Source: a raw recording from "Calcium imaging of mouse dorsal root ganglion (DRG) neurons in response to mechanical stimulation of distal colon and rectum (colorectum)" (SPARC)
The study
The authors image whole mouse DRGs (T12 to S1), ex vivo and still connected to the colorectum, to find which sensory neurons respond to mechanical and chemical stimuli of the gut and where they lie.

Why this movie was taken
It is one of many recordings, collected across ganglia, animals and stimuli; it was not chosen for what it shows. It films a live L5 DRG (female, 15.7 weeks, saline group) by widefield. VGLUT2 sensory neurons express GCaMP6f (brighter when calcium rises). The stimulus, read from the file name, is probably graded colorectal distension (15 to 60 mmHg); onset times are not recorded. Only a small share of a ganglion's neurons serve the colon. Top: fluorescence as deposited, reduced in size. Bottom: the same field, aligned, showing each spot's rise over its baseline relative to its surroundings (black none, white 4%), lightly smoothed; whole-field changes are hidden, and focus shifts, movement, debris or dust can light it up. 175 frames, 0 to 34.8 s, about 0.2 s apart, one kept in 12, so brief events can be missed. Scale unknown; the record's pixel size and frame rate do not fit this file.

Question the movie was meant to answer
Do any neurons in this ganglion change calcium during the recording, and if so which, where and when?

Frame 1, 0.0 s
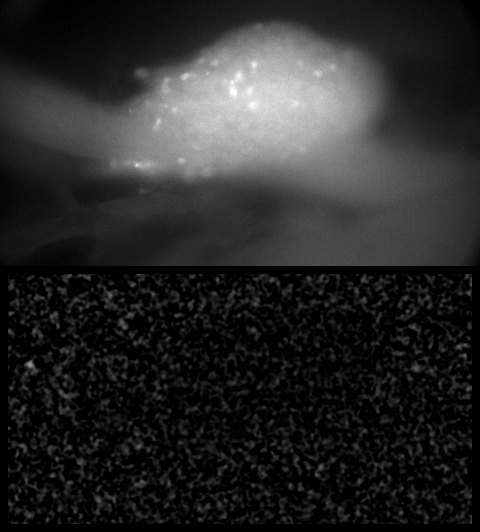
This L5 dorsal root ganglion holds the cell bodies of sensory neurons, each sending one axon branch to peripheral tissue and another to the spinal cord. The swollen ganglion narrows into nerve trunks at both ends, presumably the dorsal root and spinal nerve, though the frame does not show which is which. When distension opens mechanically gated channels in a colonic ending, spikes travel toward the cord. They can also invade the soma, where voltage-gated calcium channels let calcium in and GCaMP6f brightens, typically rising within a fraction of a second and decaying more slowly. The experiment probably asks which somata respond as colorectal pressure climbs. Most L5 afferents supply the hindlimb, so few or no responders would be expected here.

At the start the ganglion looks quiet. Scattered round somata stand out along its margins and upper surface, but steady brightness could reflect strong GCaMP6f expression, superficial position, or high resting calcium in stressed cells, so it is not evidence of firing. The diffuse glow is probably out-of-focus neurons and tissue. The baseline-corrected map shows only noise-like speckle over the ganglion; its one faint spot lies over a nerve trunk, away from the visible somata, so it is more likely debris or movement than a neuronal response.

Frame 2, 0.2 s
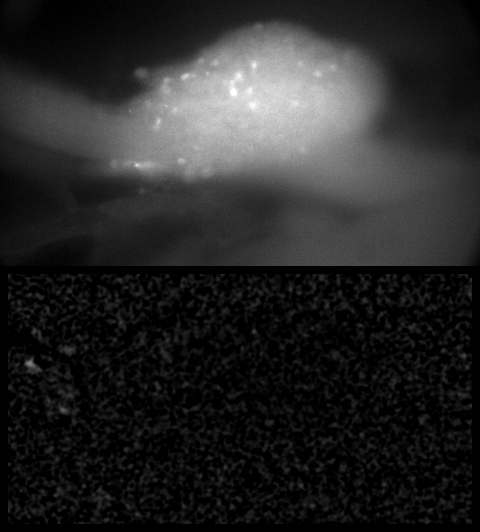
The ganglion's neurons stay quiet over this fifth of a second: no visible soma rises above the speckle in the baseline-corrected map. GCaMP6f in a strongly firing neuron could begin to brighten in this time, but a weak response might still be hidden, and one interval cannot show whether distension has begun.

The only change is in the nerve trunk on the side where superficial somata are most numerous. The earlier spot persists and lengthens slightly, and fainter patches join it nearby, with darkened areas beside them. The trunk carries mainly axons, glia and connective tissue, and no somata are visible under these patches. Bright patches paired with dark ones fit a slight shift or refocusing of the trunk better than calcium entry, which would brighten a cell without darkening its neighbours. Axonal calcium cannot be strictly excluded, but irregular patches a few percent above baseline are weak evidence for it.

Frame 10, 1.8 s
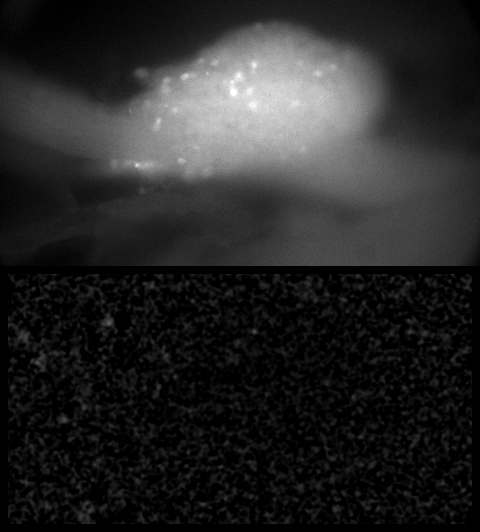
The ganglion's neurons still show no new calcium response after 1.6 s, long enough for GCaMP6f to report a vigorous burst in a soma. One bright superficial soma in the upper middle of the ganglion coincides with a faint dot in the baseline-corrected map. The dot has been there since the start, stands clear of the speckle and does not build, so it is not the onset of a burst. Calcium left over from earlier firing, or slight misalignment of a bright cell, could give it. Either distension has not begun, or it recruits no visible neuron strongly enough to detect.

The nerve trunk's brightest spot stays in place for about a second, then fades between 1.2 and 1.6 s, leaving weaker patches. Its dark neighbouring band disappears over the same period, which strengthens the earlier reading that the trunk shifted or refocused and then partly settled. Another faint patch lies beyond the tissue edge, where there is no visible soma, so it is probably drifting debris, movement or background noise.

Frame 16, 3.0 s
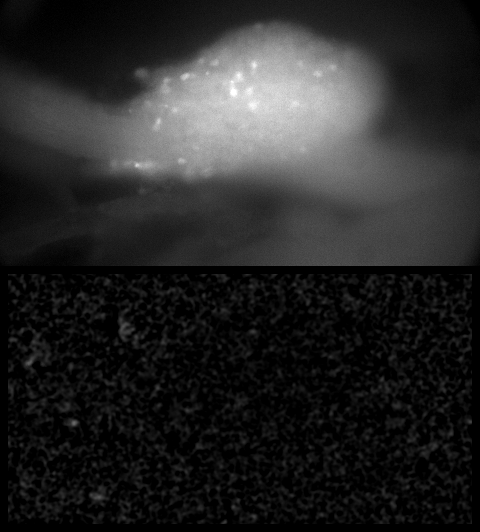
The ganglion's neurons remain quiet through 3 s: no soma brightens and then decays as GCaMP6f would after a burst of spikes. The superficial soma in the upper middle keeps the faint dot it has had since the start, neither building nor falling away quickly, so a fresh response there gains no support. Either distension has not begun, or any input reaching L5 is too sparse or weak, or enters cells too deep, to detect here.

The small spot at the trunk's lower margin brightens slightly while creeping toward the ganglion. A soma is anchored among its satellite glia and would brighten in place, so drifting debris or tissue movement is more likely. A spreading axonal signal is a poor fit, because this compact spot moves far more slowly than spikes travel. The patch beyond the tissue edge vanishes, then a curved one appears nearby, also without a visible cell beneath it. In the trunk, the irregular patch briefly gains a sharp dark border, which again favours movement over calcium entry.

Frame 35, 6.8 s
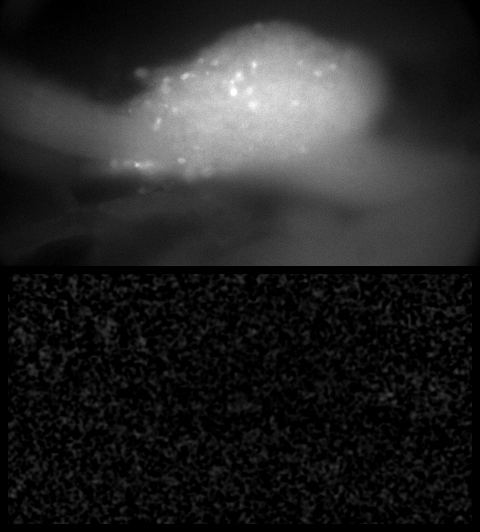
The ganglion's neurons give no burst-like response through 6.8 s: no soma lights up and then decays in place. The dot over the upper-middle soma is weaker but still present. A decline this slow, lasting many seconds in a brightly labelled cell, fits bleaching or a small change of focus or alignment better than a burst, though slowly falling resting calcium cannot be excluded. From about 5.6 s the whole ganglion creeps crestward by a few percent of a soma's width, possibly the first mechanical sign of the stimulus.

The nerve trunk's patches brighten around 3.6 s, again beside darkened areas, and largely fade by 4.8 s. The small spot at the trunk's lower margin is back by 5.2 s, gone at 5.6 s and bright again by 6.2 s, each time close to where it was at 3.0 s, which favours a fixed structure moving in and out of focus over drifting debris. Such recurrence suggests the trunk is being repeatedly tugged or lifted, perhaps by bath flow or the attached gut, though too few cycles are visible to call it rhythmic. Repeated axonal bursts would be an alternative, but no soma brightens with these episodes.

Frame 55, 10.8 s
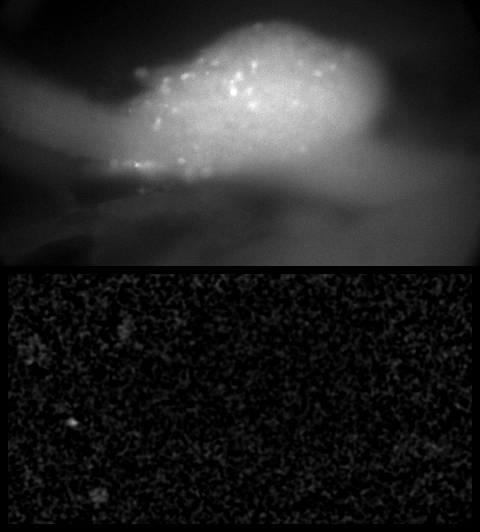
The ganglion's neurons still give no burst-like calcium response through 10.8 s. The upper-middle soma's dot goes on fading slowly, and no other visible soma rises clearly above the speckle, so any distension under way is not driving L5 cells strongly enough to register here, though deep or weakly responding cells could be missed. The ganglion holds the tiny crestward shift it began at about 5.6 s.

The nerve trunk changes again. The small structure at its lower margin is back by 7.4 s and comes and goes until 10.2 s, then becomes brighter and more compact by 10.8 s, with its peak more than a soma's width nearer the ganglion. Irregular patches higher in the trunk wax and wane. Persistence and brightening alone could fit local calcium entry, but no soma is visible there, and a shifting peak favours movement or refocusing. At 10.8 s, diffuse patches also appear beyond the tissue edge near the trunk–ganglion junction and over the tissue below the ganglion. Their simultaneous appearance outside the ganglion probably reflects preparation movement or drifting material rather than neuronal recruitment.

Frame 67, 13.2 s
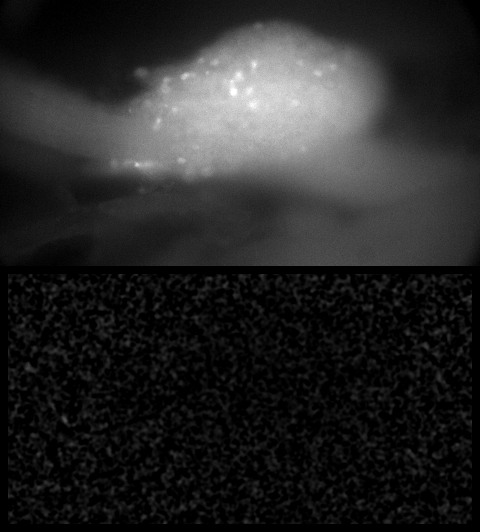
The ganglion's neurons show no clear burst through 13.2 s. A faint compact spot does build slowly beside the row of bright somata on the lower margin, reaching about 1% by the end. A weak, gradual calcium rise could do this, but so could a bright cell edging into focus, so it is only a doubtful candidate. The ganglion relaxes slightly near 11.4 s and from about 12.3 s shifts crestward again, roughly twice as far as before, still under a tenth of a soma's width. If those shifts come from the gut being inflated, the stimulus is already under way.

The trunk's lower-margin structure loses most of its brightness between 10.8 and 11.2 s. GCaMP6f could fall that fast after a brief burst, but the remnant then changes outline and shifts slightly instead of decaying in place. Higher in the trunk, a patch brightens at 11.2 s, becomes a crescent around a dark centre, and fades to a trace by 12.8 s. That paired edge is what a displaced or refocused structure would give, so movement remains the better explanation. The diffuse patches outside the ganglion fade over the following one to two seconds, consistent with a passing disturbance rather than neuronal recruitment.

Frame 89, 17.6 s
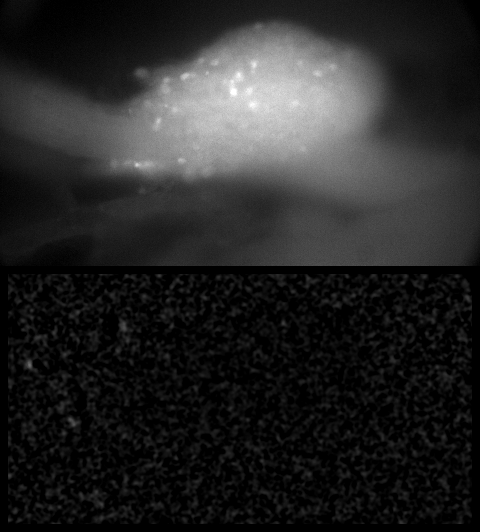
A small spot within the ganglion, near its upper crest, now gives the first plausible neuronal calcium response. It is faint by about 15.0 to 15.4 s, strong from 15.8 to 17.0 s with peaks near 16.0 and 16.8 s, and a faint trace by 17.6 s. The raw fluorescence there rises about 3%, several times the frame-to-frame noise. It is as wide as a soma and stays in place to within a fraction of its width, which fits GCaMP6f reporting a short burst, perhaps two clusters of spikes, that opened the soma's calcium channels. No distinct soma stands out there in the raw image, so the cell may be dim at rest or partly buried, with overlying glow diluting its rise. The faint spot by the lower-margin somata peaks near 14.8 s at little more than 1% and fades by about 17 s, too slow and weak to count as a clear response.

The crest cell brightens nearly three seconds into the ganglion's second crestward shift and fades as that shift relaxes from about 17 s. Without a pressure record, a link to the colon and spontaneous firing both remain possible. A local focus shift is less likely, because the ganglion's position was nearly steady when the spot appeared. The trunk patches keep changing shape and brightness, which still fits movement.

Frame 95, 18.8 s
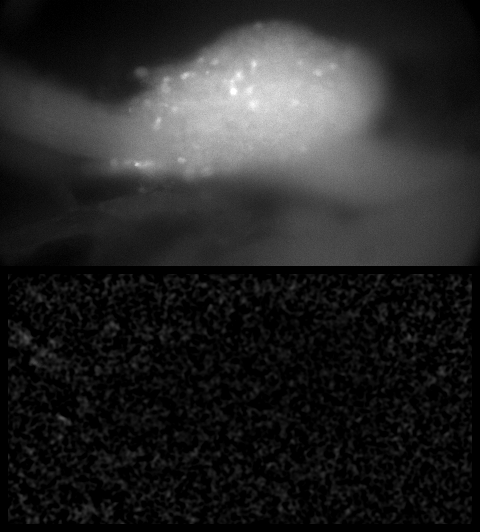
The candidate neuron near the ganglion's crest has returned to baseline: its trace sinks into the speckle between 17.8 and 18.8 s. If the earlier flash was calcium, the cell probably fired one short burst, after which calcium was pumped out or buffered and GCaMP6f dimmed. A slowly adapting afferent held under steady distension would be expected to keep firing, so a sustained response in this cell is not supported.

The ganglion relaxes back by 18.4 s and is pushed crestward again from about 18.6 s, its third displacement. They have started roughly 6.5 s apart and each lasted about five seconds. In the same kind of preparation, distension was given as 5 s steps of 15, 30, 45 and 60 mmHg (PMC6513768), so these displacements probably mark the pressure steps pulling on the nerve, although no pressure is recorded here.

The trunk's lower-margin structure nearly disappears at 17.8 s, returns as a compact spot by 18.2 s, then stretches into a thin streak shifted slightly away from the ganglion. Higher up, irregular patches with dark borders broaden by 18.8 s. These changes again fit tugging or refocusing better than axonal calcium.

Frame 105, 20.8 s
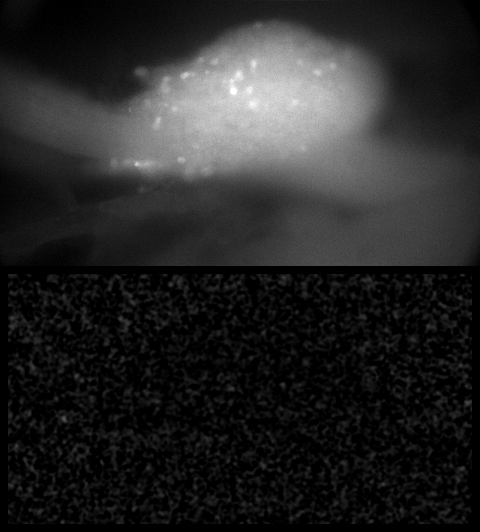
The ganglion's neurons stay quiet from 18.8 to 20.8 s, although the third crestward displacement now reaches about a sixth of a soma's width, presumably a stronger distension step than the last. The candidate cell near the crest does not fire clearly again: a glimmer at 19.4 s is several times weaker than its flash and appears just after the ganglion moves, so it is not convincing. An afferent excited by the second step should respond at least as well to a stronger one, so this weakens the case that its burst was driven by distension and leaves spontaneous firing or an artefact more likely.

The nerve trunk's two active places now rise and fall roughly together. The upper patches and the lower-margin structure weaken by 19.4 s, strengthen by 19.8 s, lengthen along the trunk at 20.2 to 20.4 s, then largely vanish by 20.8 s. A patch in the separate tissue below the ganglion also strengthens at 19.8 s and is gone at 20.8 s. Axonal calcium would not readily explain that shared timing, whereas a common tug on the preparation, probably from the attached gut, would.

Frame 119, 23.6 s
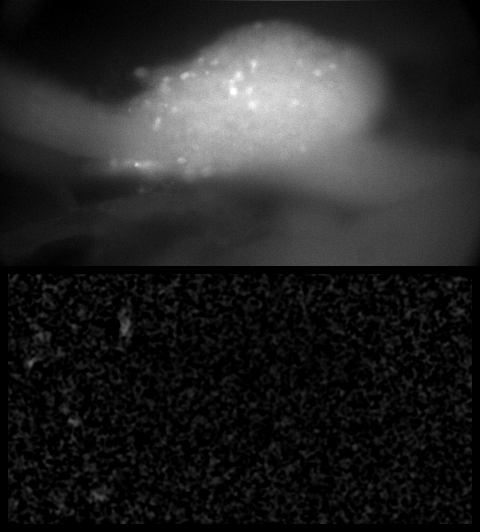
The ganglion's neurons still show no convincing calcium response through 23.6 s, which covers the whole of the third displacement. The candidate cell near the crest does not flash again, now about seven seconds after its single event. A faint smudge at the ganglion's lower margin at 21.2 s is gone by 21.8 s. It has no clear soma-like outline and appears with patches elsewhere, so movement explains it better than a burst of spikes.

The ganglion stays displaced until about 23.2 s, then springs back about halfway by 23.6 s, probably as the pressure step ends. The trunk, its lower-margin structure and the tissue below the ganglion brighten together at 21.2 s, then fade almost completely by 22.2 s. The lower-margin structure returns first, at 22.6 s, followed by a curved streak in the trunk at 23.2 s. As the ganglion springs back, an elongated patch appears just beyond the tissue edge near the trunk–ganglion junction, a little nearer the ganglion than the fainter one of 21.2 s. Signal where no cells are visible, timed to a recoil of the tissue, favours tugging or refocusing over axonal calcium.

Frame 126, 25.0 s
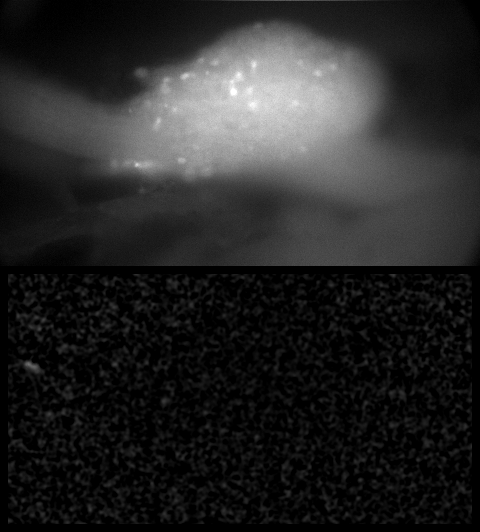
The ganglion's neurons still give no convincing calcium response through 25.0 s, and the candidate cell near the crest stays silent more than eight seconds after its flash. A faint, roughly soma-sized dot appears at 25.0 s in the ganglion's tapered end, near the trunk junction. It barely exceeds the speckle and was absent 0.2 s earlier, so it could be noise or the start of a small response. Only persistence followed by decay in place would favour calcium.

The preparation is disturbed again. The trunk's lower-margin structure, the patch beyond the tissue edge and the tissue below the ganglion all weaken at 24.0 s, return by 24.4 to 24.6 s and vanish by 25.0 s. The upper trunk patch instead strengthens at 24.0 s, bends around a dark border and survives as a short streak. This linked timing across tissue and cell-free space, with one site out of step, fits tilting or refocusing better than axonal firing.

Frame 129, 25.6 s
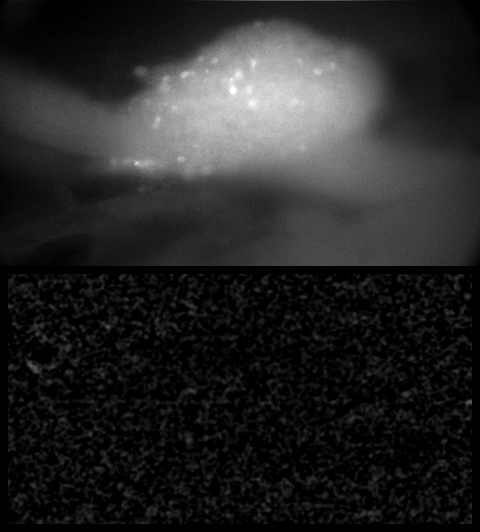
The ganglion's neurons stay quiet through 25.6 s, even as the ganglion is pushed crestward a fourth time. It jumps between 25.0 and 25.2 s and by 25.6 s sits about a quarter of a soma's width from its resting place, already the largest displacement so far and again about 6.5 s after the last one began. This is probably the highest pressure step. The candidate cell near the crest remains silent. The faint dot in the tapered end is gone by 25.2 s; GCaMP6f normally dims more slowly than that after a burst, so the dot was probably noise.

Faint curved marks inside the ganglion at 25.4 and 25.6 s, and a weak spot near the lower-margin somata at 25.6 s, appear only after the jump. The curves have no round, soma-like outline, and the spot has not yet persisted. Specks fixed in the optics would light up like this when the image is realigned to a shifted ganglion.

The trunk shows the same disturbance. Its upper patch dims and narrows to a slanting streak by 25.4 s, then borders a widening dark area at 25.6 s, which fits displacement or refocusing better than calcium entry into axons.

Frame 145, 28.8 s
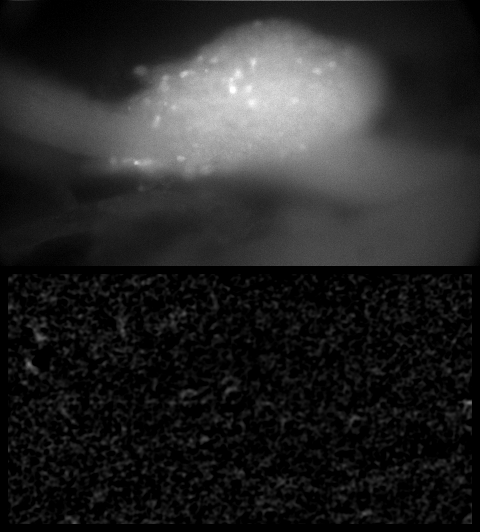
The ganglion's neurons still show no convincing calcium response through 28.8 s, although the ganglion is now held about a third of a soma's width toward its crest, its largest displacement. The candidate cell near the crest stays silent about twelve seconds after its flash, so what is probably the strongest distension step does not drive it. In the same kind of preparation all seven colorectal afferents found in L5 were high-threshold cells, a class that responds to every step from 30 mmHg up (PMC6513768), and the single earlier flash does not follow that pattern.

Two faint arcs inside the ganglion and weak spots by the lower-margin somata persist throughout, long enough to suggest sustained firing. However, the arcs are open curves rather than filled somata, and all these marks last as long as the displacement. Arcs also appear at nearly the same camera positions in a recording of another animal's ganglion, so they are almost certainly dust on the optics; the spots probably have a similar origin. A straight line crossing tissue and background near mid-field is likewise a fixed camera pattern.

The trunk's upper patch fades by 26.6 s and returns at 28.2 s. By 28.8 s two patches flank a dark area, as the spot beyond the tissue edge also reappears, again favouring movement over axonal calcium.

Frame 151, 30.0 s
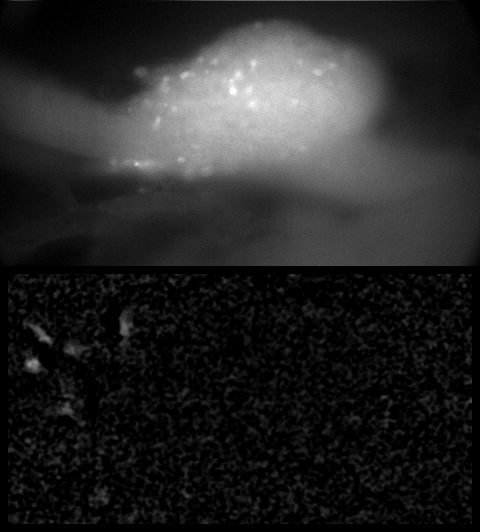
The ganglion's neurons remain without a convincing calcium response through 30.0 s, so the fourth and largest displacement passes without recruiting a visible cell. The candidate cell near the crest has not flashed again in about thirteen seconds. At 29.8 to 30.0 s the ganglion abruptly loses about half of its crestward shift, nearly five seconds after it was pushed, as expected if a pressure step has ended. The arcs inside the ganglion disappear at that moment, which confirms that they came from the displacement rather than from sustained firing.

The nerve trunk is disturbed again, and more widely. Its two flanking patches persist through 29.4 s, while its lower-margin structure flickers faintly. From 29.6 to 30.0 s these sites strengthen, a new patch appears within the trunk, and the area beyond the tissue edge near the junction brightens sharply beside a dark region. The tissue below the ganglion also shows a weak patch by 30.0 s. Axonal calcium could not light up cell-free space, so a shared tug or refocusing, coinciding with the ganglion's release, remains the likelier cause.

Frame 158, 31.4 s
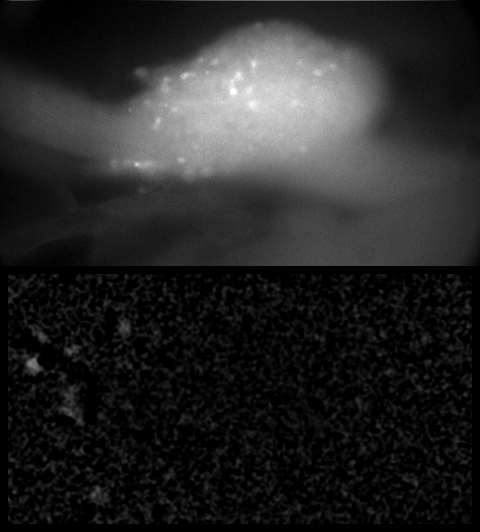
The ganglion's neurons remain quiet through 31.4 s: no visible soma rises above the speckle, and the candidate cell near the crest has not flashed again in over fourteen seconds. The ganglion drifts most of the way back toward its resting place, so if its shifts track the gut, the pressure has now been released and no cell fires detectably afterwards.

The nerve trunk stays disturbed instead of recovering quickly, as it did in several earlier episodes, and it sits slightly displaced relative to the ganglion. Its brightest patch persists throughout, beside a dark area. The patch beyond the tissue edge nearly vanishes at 30.4 s, returns by 31.0 s and weakens again by 31.4 s. As it returns, the trunk's lower-margin structure broadens into a faintly striped area bordered by dark bands. Prolonged axonal firing could sustain a calcium signal in the trunk, but not the matching return in cell-free space or the dark borders, so tugging or refocusing remains likelier. The stripes could be nerve fibre bundles or a fixed camera pattern exposed by realignment.

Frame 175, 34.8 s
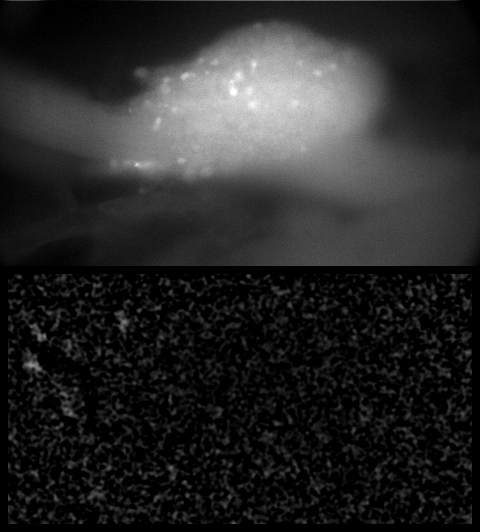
The ganglion's neurons stay quiet to the end of the recording: no soma rises above the speckle, and the candidate cell near the crest has not flashed again in about eighteen seconds. The coarser speckle at 34.8 s covers tissue and background alike, so it is noise rather than broad recruitment.

The nerve trunk remains displaced. Its patches flank a persistent dark band, while its striped lower-margin area weakens by 33.6 s and partly returns. The patch in cell-free space beyond the edge is present through 32.6 s, absent from 33.2 to 34.2 s and back at 34.8 s, which again points to tugging or refocusing rather than axonal calcium.

Overall, the movie offers one plausible brief soma response, near the crest at about 16 s, unrepeated. The four growing displacements of the ganglion suggest that the distension steps did fall within the recording, so the silence during the last two probably means that colonic input to the visible part of L5 is very sparse, although deep or weak responders could be missed.

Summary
In this L5 ganglion, sensory somata sit beside the path that carries spikes from peripheral endings to the spinal cord. Spikes that invade a soma open voltage-gated calcium channels, and GCaMP6f reports the calcium that enters. One soma-sized spot near the ganglion's crest became visible at about 15.0 to 15.4 s, was strong from 15.8 to 17.0 s with two peaks, and was at baseline by about 18.8 s. Its raw fluorescence rose about 3% without moving, which fits a short burst in one cell that never clearly repeated. A fainter spot by the lower-margin somata built slowly from about 10 s to little more than 1% at 14.8 s and is doubtful.

The whole ganglion shifted crestward four times, from about 5.6, 12.3, 18.6 and 25.1 s, each time for about five seconds and each time farther, from a few percent to a third of a soma's width. In the same kind of preparation, distension was given as 5 s steps of 15, 30, 45 and 60 mmHg (PMC6513768), so these shifts probably mark the steps. The nerve trunk changed repeatedly. One set of patches, including some in cell-free space, was strongest between the shifts and after the last one; another was stronger during the first three. Tugging or refocusing explains them better than axonal calcium.

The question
The movie answers this partly. One probable neuron, near the crest, brightened between about 15.0 and 18 s. It began nearly three seconds into the second displacement, faded as that ended, and stayed silent through the third and fourth. A distension-sensitive afferent should respond at least as well to stronger steps, so this burst was probably not driven by pressure, although the pressure record is missing. A passing particle cannot be fully excluded.

No sustained or widespread response was detectable in visible somata. In the same kind of preparation only 7 of 791 colorectal afferents lay in L5 (PMC6513768), so this silence is expected, but deep or weak responders could be missed and a change shared by the whole field would be hidden. The upper-middle soma's faint signal declined slowly from the start, more like bleaching or alignment than firing. The arcs from 25.4 to 29.8 s appear near the same camera positions in another animal's ganglion, so they are almost certainly dust. The trunk signals look like movement.

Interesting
1. *One brief, isolated flash at about 16 s.* It is most simply spontaneous firing, perhaps in a cell unrelated to the colon. In a second L5 distension recording from this mouse this site stayed dark, while another crest spot flashed twice, also not during the largest steps. Confidence that the flash is neuronal is moderate; that it reports distension, low. Repeated, time-stamped distensions and retrograde labelling from the colon would test this.

2. *A minority of somata are steadily much brighter than their neighbours.* They may express more GCaMP6f, lie closer to the surface, or hold high resting calcium after dissection. The brightness difference is clear, but its cause is unknown. Optical sectioning, a reference fluorophore, a viability dye and a final potassium depolarization would separate these.

3. *The ganglion's movement may record the stimulus.* Its stepped, growing shifts recur on a similar schedule in the second L5 distension recording, whereas a shear recording of the same ganglion shows one long shift. Tension from the inflated gut is the likely cause, though the valves or bath level could contribute. The published bath contains nifedipine (PMC6513768); if it was used here, spontaneous gut contraction is less likely. Logging pressure while filming the gut would test this, and blocking spikes with tetrodotoxin or lidocaine would check for axonal calcium.

